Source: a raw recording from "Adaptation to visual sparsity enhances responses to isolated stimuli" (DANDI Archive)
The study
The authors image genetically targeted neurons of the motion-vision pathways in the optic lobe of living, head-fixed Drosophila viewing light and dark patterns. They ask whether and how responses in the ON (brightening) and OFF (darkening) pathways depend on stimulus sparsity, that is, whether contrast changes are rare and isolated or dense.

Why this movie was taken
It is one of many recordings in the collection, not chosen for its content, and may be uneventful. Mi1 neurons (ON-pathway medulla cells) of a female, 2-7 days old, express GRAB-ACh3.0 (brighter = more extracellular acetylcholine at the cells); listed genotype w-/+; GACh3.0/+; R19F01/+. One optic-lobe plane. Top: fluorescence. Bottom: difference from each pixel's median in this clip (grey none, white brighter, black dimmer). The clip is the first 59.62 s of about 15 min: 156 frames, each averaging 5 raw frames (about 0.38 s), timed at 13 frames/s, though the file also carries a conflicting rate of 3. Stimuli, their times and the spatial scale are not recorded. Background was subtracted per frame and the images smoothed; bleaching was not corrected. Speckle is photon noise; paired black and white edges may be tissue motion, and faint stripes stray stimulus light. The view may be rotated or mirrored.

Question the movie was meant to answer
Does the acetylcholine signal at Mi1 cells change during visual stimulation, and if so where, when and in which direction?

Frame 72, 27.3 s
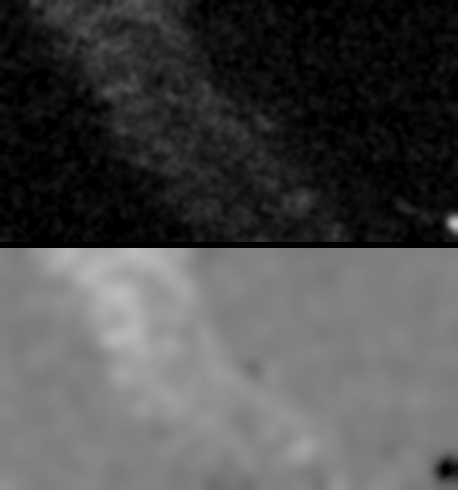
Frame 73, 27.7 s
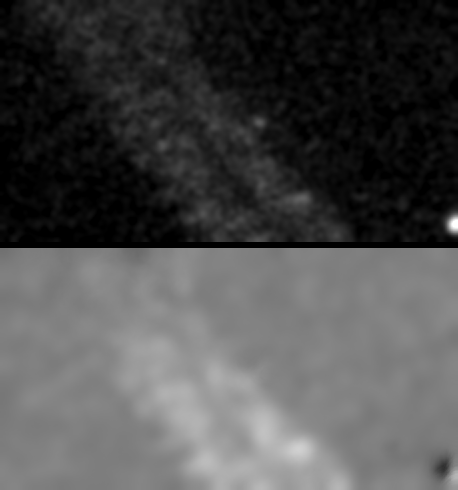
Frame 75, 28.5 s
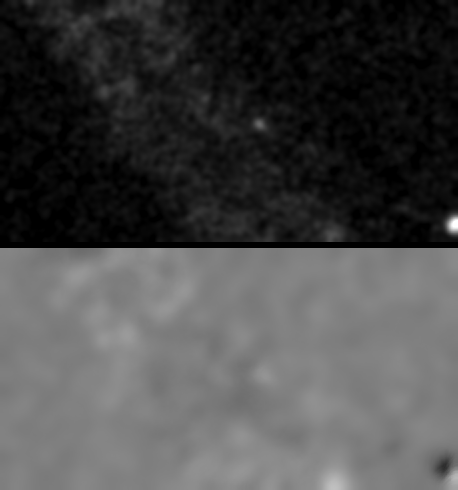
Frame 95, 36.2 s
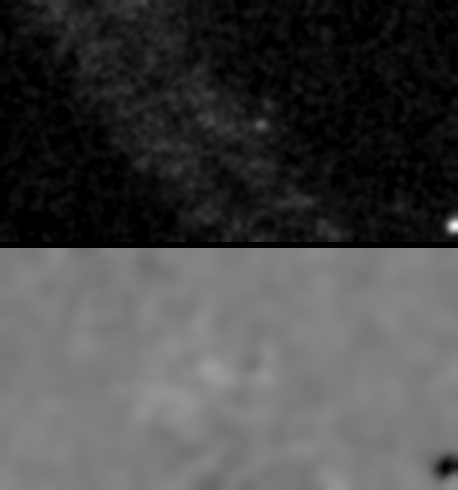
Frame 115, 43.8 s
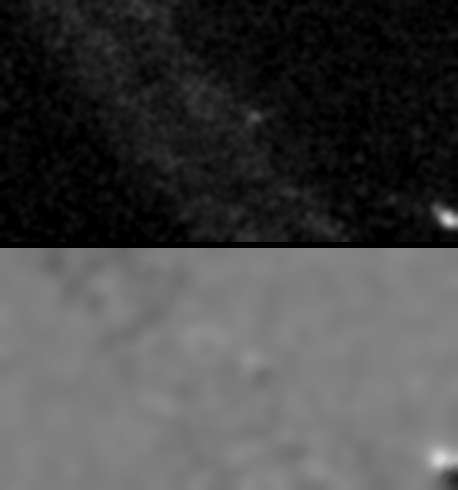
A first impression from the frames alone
Four acetylcholine waves cross the Mi1 columns in both directions and at different speeds. Seen: the raised signal runs far to near at 26.9-28.5 s, near to far at about 37.3-39.2 s, near to far again at 45.4-46.2 s, and far to near at 55.8-56.9 s. The crossing takes about 0.8 to 2 s. Established: the medulla is retinotopic, so an edge should recruit columns in order. Inference: these are moving ON edges. The two waves in the same direction differ about twofold in speed, which could mean different edge velocities or edge directions oblique to the imaged row of columns. The background does not state that waves would appear.

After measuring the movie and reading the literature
Acetylcholine sweeps follow edges crossing the fly's view
Bands of acetylcholine signal cross the fly's medulla at about the same four times in five of five flies, most simply because the eye's map is being scanned by light edges moved one way and then back, although no stimulus record exists to prove it.

What is missing comes first: no stimulus log, no inert-sensor control and no focus correction exist here, so the cause of these waves is inferred.

Mi1 cells sit in the columns of the medulla, each column looking at one point of the visual field. Four times in this minute a band of raised acetylcholine signal runs along the row. Arrival time shifts along the band by +2.6, -3.9, -2.8 and +2.4 frames (0.9-1.5 s), with bin peaks near ten times noise. The reader's directions are right for 4 of 4 waves. The two same-direction waves differ 1.4-fold, not twofold.

The same analysis finds no sweeps in quiet windows and almost no delay in six whole-band flashes, so neither peak-picking nor frame averaging creates the order. Rigid movement would change a third of the band by 17% at most, and the surroundings stay flat. Bright spots did shrink or dim around waves 1 and 2, so focus may add something there; they were steady in waves 3 and 4.

Events near these four times occur in 5 of 5 acetylcholine flies, and one glutamate fly shows dimming in one layer. Activity on one clock across animals is best explained by the stimulus. Significant order along the band was found in 14 of 20 fly-waves, all in the main movie's direction; six were unclear.

If an edge crosses the view and another returns, its two arrival times at any point add to a constant. Waves 3 and 4 do this in 5 of 5 flies (SD 0.12 frame; 0.34-0.46 using the middle of the band alone), and waves 1 and 2 more loosely. I chose this pairing after seeing the data; allowing for that, p = 0.0045 from five flies. Within single flies the slopes scatter around the expected -1, from -0.16 to -1.64, and two flies are weak. The glutamate fly cannot tell the pairings apart.

The simplest reading is two out-and-back pairs of light edges, probably on two axes at different angles to the imaged row. Light polarity rests on Mi1's known calcium rise to light and L1's negative response to it. Edge speed and axis are untested.

The source paper could not be opened, and its abstract does not mention this. The nearest paper opened, PMC13211874, reports Mi1 calcium responses to light; only the acetylcholine arrival order along the columns is added. A moving edge recruiting a retinotopic map in order is expected, so the finding is sound but ordinary.

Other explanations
1. Tissue motion or focus as the whole cause: about 0.03. For: spot size changes near waves 1-2. Against: rigid shift gives at most 17%; waves 3-4 come with steady spots; shared times in five flies.
2. Stray stimulus light: about 0.01. Against: flat outside the band; glutamate signal has the opposite sign.
3. Spontaneous or laterally spreading wave: about 0.03. Against: shared clock and paired timing. Lateral spread riding on an edge response is not excluded.
4. Edges differing in speed rather than axis: about 0.15. The pairing argues for opposite movements but does not measure edge speed, and pair 1-2 has unequal delays in the main movie.
5. Bars or dark edges instead of light edges: about 0.12. Transmitter signs favour light, but no log exists.

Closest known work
Nearest opened: PMC13211874 (passages). Same: two-photon imaging of Mi1 shows a transient rise to light, and columnar C2 and C3 respond to ON edges moving in eight directions without preference. Differs: calcium rather than acetylcholine, and per-cell responses rather than arrival order in the passages read. What is left as new: only the arrival order of the acetylcholine signal along Mi1 columns and the paired timing across flies.
PMC8967382 (opened, passages): moving ON edges; L1 calcium responds negatively to increments. Differs: L1, calcium.
PMC10522332 (opened, passages): two-photon imaging at 930 nm and 6-13 Hz, with T4/T5 regions sorted by light against dark edges. Differs: T4/T5, HS and CH calcium.
PMC8371135 (opened): my search words found no match; nothing taken.
PMC3088675 (not opened; abstract): optic-lobe neurons in retinotopic columns.

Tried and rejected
Rigid motion, stray light, saturation and repeated frames as causes. Peak-picking bias, tested on flashes and quiet windows. Other pairings of the waves. A twofold speed difference: measured 1.4-fold. The wave-4 window first started at frame 144 by hand; other windows give the same pairing. Not run because the data are absent: alignment to a stimulus log, mutant or inert sensor, receptive-field mapping, true focal motion correction, raw-rate timing.

